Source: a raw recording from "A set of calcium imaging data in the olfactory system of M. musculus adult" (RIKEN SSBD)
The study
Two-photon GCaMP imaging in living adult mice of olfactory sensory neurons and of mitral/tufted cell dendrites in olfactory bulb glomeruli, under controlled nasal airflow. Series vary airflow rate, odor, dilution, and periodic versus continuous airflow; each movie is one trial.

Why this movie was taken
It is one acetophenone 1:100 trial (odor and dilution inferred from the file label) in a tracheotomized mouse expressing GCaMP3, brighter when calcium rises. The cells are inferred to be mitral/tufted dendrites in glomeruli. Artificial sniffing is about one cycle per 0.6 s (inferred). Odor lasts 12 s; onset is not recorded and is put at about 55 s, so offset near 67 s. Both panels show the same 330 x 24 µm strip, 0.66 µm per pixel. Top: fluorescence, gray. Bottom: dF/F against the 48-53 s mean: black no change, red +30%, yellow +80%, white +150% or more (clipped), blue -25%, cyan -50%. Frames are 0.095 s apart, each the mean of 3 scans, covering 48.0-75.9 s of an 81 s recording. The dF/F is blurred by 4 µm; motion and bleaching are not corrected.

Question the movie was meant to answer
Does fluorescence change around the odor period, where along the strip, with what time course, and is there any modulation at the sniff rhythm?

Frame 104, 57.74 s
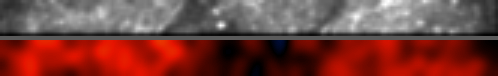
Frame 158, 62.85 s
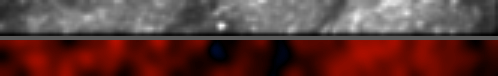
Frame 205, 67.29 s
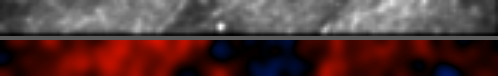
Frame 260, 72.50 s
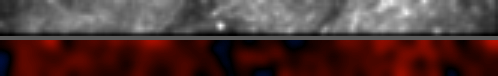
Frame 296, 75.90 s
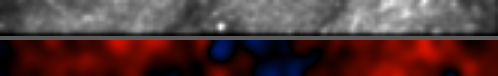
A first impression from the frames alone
The first glomerulus responds a second time near estimated odor offset while far tufts lose their response. First-glomerulus tufts fell from about +50% to a plateau of about +7 to +15%, then climbed again from about 66.8 s to about +31% at 67.7 s and +28% at 68.8 s. The kymograph shows this as a second bright block, lasting about 3 s. Far tufts, bright at 67.10 s, are near baseline by 67.86-68.71 s. The opposite signs argue against a general change in illumination, focus or airflow. Possible causes are release from periglomerular or lateral inhibition, an off response in the sensory neurons, or an airflow or concentration change at valve closure that affects the two receptor types differently. Odor offset is only estimated.

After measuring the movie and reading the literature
One glomerulus responds again as the odor ends
In one recorded trial, one of three imaged units of a mouse's smell center, having mostly adapted to a long odor, brightened again for about three seconds near the estimated end of the odor, while another unit that had responded lost its response.

What could not be tested comes first. There is one trial, no valve record, no other movie, no sensory-axon imaging and no pharmacology. Dependence on odor offset and every mechanism are therefore inferred.

What is seen: mitral/tufted dendrites of three glomeruli were followed through one acetophenone trial. The first glomerulus (G1) rose at about 55.5 s, peaked at +61% and sagged to +12-18%. At about 67.0 s it rose again, to +37%, and 5 of 5 sniffs exceeded every one of 7 plateau sniffs; 23 of 24 blocks within it did so on average, against 0 of 9 in the middle glomerulus and 0 of 18 in the far one, where 15 of 18 fell below plateau. The step was the second largest of 45, after odor onset. The first reader's observation is confirmed for 1 of 3 glomeruli, once.

Could processing produce it? The frames average three scans, which blurs within-sniff timing but cannot create a 3 s rise in one glomerulus. The rise is present in gray fluorescence without the dF/F panel, and survives motion correction. The excerpt stops at 75.9 s and offers about 7 s of pre-odor baseline, so rare spontaneous bursts are poorly excluded. A small change in the lower edge of a bright spot during the plateau leaves slight focal movement possible.

Explanation: the second rise begins 11.4-11.5 s after the first while the far response ends, so an offset event is the natural reading (about 65%). Release from inhibition and release or off responses of the sensory neurons remain about equal. The added signal is spread differently from the onset response: 0.24 correlation against 0.64 for an amplitude-matched part of the first decay, and -0.15 against 0.62 after removing resting brightness. That hints at postsynaptic sorting among dendrites. Against it, a post-odor reference raises the correlation to 0.59-0.61. Sniff timing adds nothing: the lag to the far glomerulus, 42 ms (12-79), overlaps plateau and pre-odor values. Release by the far glomerulus itself is unlikely, as G1 rises about a sniff before that one clearly falls. Slight rises in the other two glomeruli just before 67 s leave a brief concentration or flow change possible.

Nearest known: PMC3578271 shows OFF responses in 2% of responding glomerular regions and 3% of juxtaglomerular cells, and rebound in some inhibited neurons. Possibly new is the adapted ON response followed by a second rise with an uneven dendrite map, in one event. The probable source paper (Iwata 2017) could not be read and may plot it. A modestly interesting new case of a known kind.

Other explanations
1. Bulbar release from inhibition, about 35%. For: uneven recruitment across the glomerulus; near-simultaneous with G3's decline. Against: G1 jumps about one sniff before the clear G3 fall, so G3 is an unlikely source; glomeruli outside the strip are unseen. Untested.
2. Sensory-neuron origin (release from saturation, block or antagonism as concentration falls, or a receptor off response), about 30%. For: G1 responded first, most strongly, and sagged most. Against: one shared input predicts a more similar map, although sister cells with different thresholds could differ. Untested.
3. Airflow or concentration transient at valve closure, about 15%. For: no valve or flow record; G2 and G3 rise slightly at 66.0-67 s. Against: 0 of 27 blocks in G2 and G3 show the sustained rise, and their sniff timing is steady.
4. Spontaneous or unrelated burst, about 17%. For: one event; later drift of about 0.1 in G3. Against: the step is more than twice the largest pre-odor step, and the timing fits; but only about 7 s of pre-odor baseline were available.
5. Motion, focus or illumination, about 3%. Against: opposite signs, and the rise survives motion correction. For: small change in the bright spot's lower edge during the plateau.

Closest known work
Nearest: PMC3578271 (opened, passages), two-photon calcium imaging in the mouse bulb. Same: transient calcium rise at odor offset, proven with three pulse durations, in 3% of 1073 responding juxtaglomerular cells and 2% of 91 responding glomerular regions; rebound firing in 4 of 7 inhibited neurons. Differs: not mitral/tufted-specific dendrites; passages read treat OFF and ON responses as separate classes. Left as possibly new here: an ON response, adaptation and a second rise in the same glomerulus, with an uneven dendrite map; one event only.
PMC6662826 (opened, passages): tufted/mitral post-odor Off activity altered by loss of EPL interneuron inhibition. Differs: no single-glomerulus dendrite map.
PMC8059884 (opened, passages): adapting, facilitating, prolonged and biphasic glutamate input to mitral/tufted glomeruli. Differs: no offset rebound in the passages read.
PMC8127944 (opened, passages): includes 1 s after odor because inhibition can cause rebound in tufted cells, citing Cavarretta 2018.
PMC6175855 (opened, passages): a few mitral signals outlast stimulation of one glomerulus.
PMC8578712, PMC11908152, PMC7335155, PMC6597857, PMC4219419, PMC4585128, PMC8275716, PMC3027679 (opened by keyword only): no offset rebound in the returned passages.

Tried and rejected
- Lateral drift: simulated shifts change the G1 mean by at most 0.3%; motion correction leaves the rise and the maps unchanged.
- Focus: not fully rejected; bright-spot peak stable but its lower edge changed after 61 s.
- Spread from surroundings: dark gap above its plateau range in 1 of 5 sniffs, below it in 2 of 5.
- Release from G3's inhibition specifically: G1 jumps before G3 clearly falls.
- Second map unrelated to the first: not sustained, 0.59-0.61 with a post-odor reference.
- Distinct sniff phase of the second response: rejected, confidence intervals overlap plateau and pre-odor.
- Averaging or display: rise measured in gray fluorescence rather than the color panel, in 5 of 5 sniffs and 23 of 24 blocks.

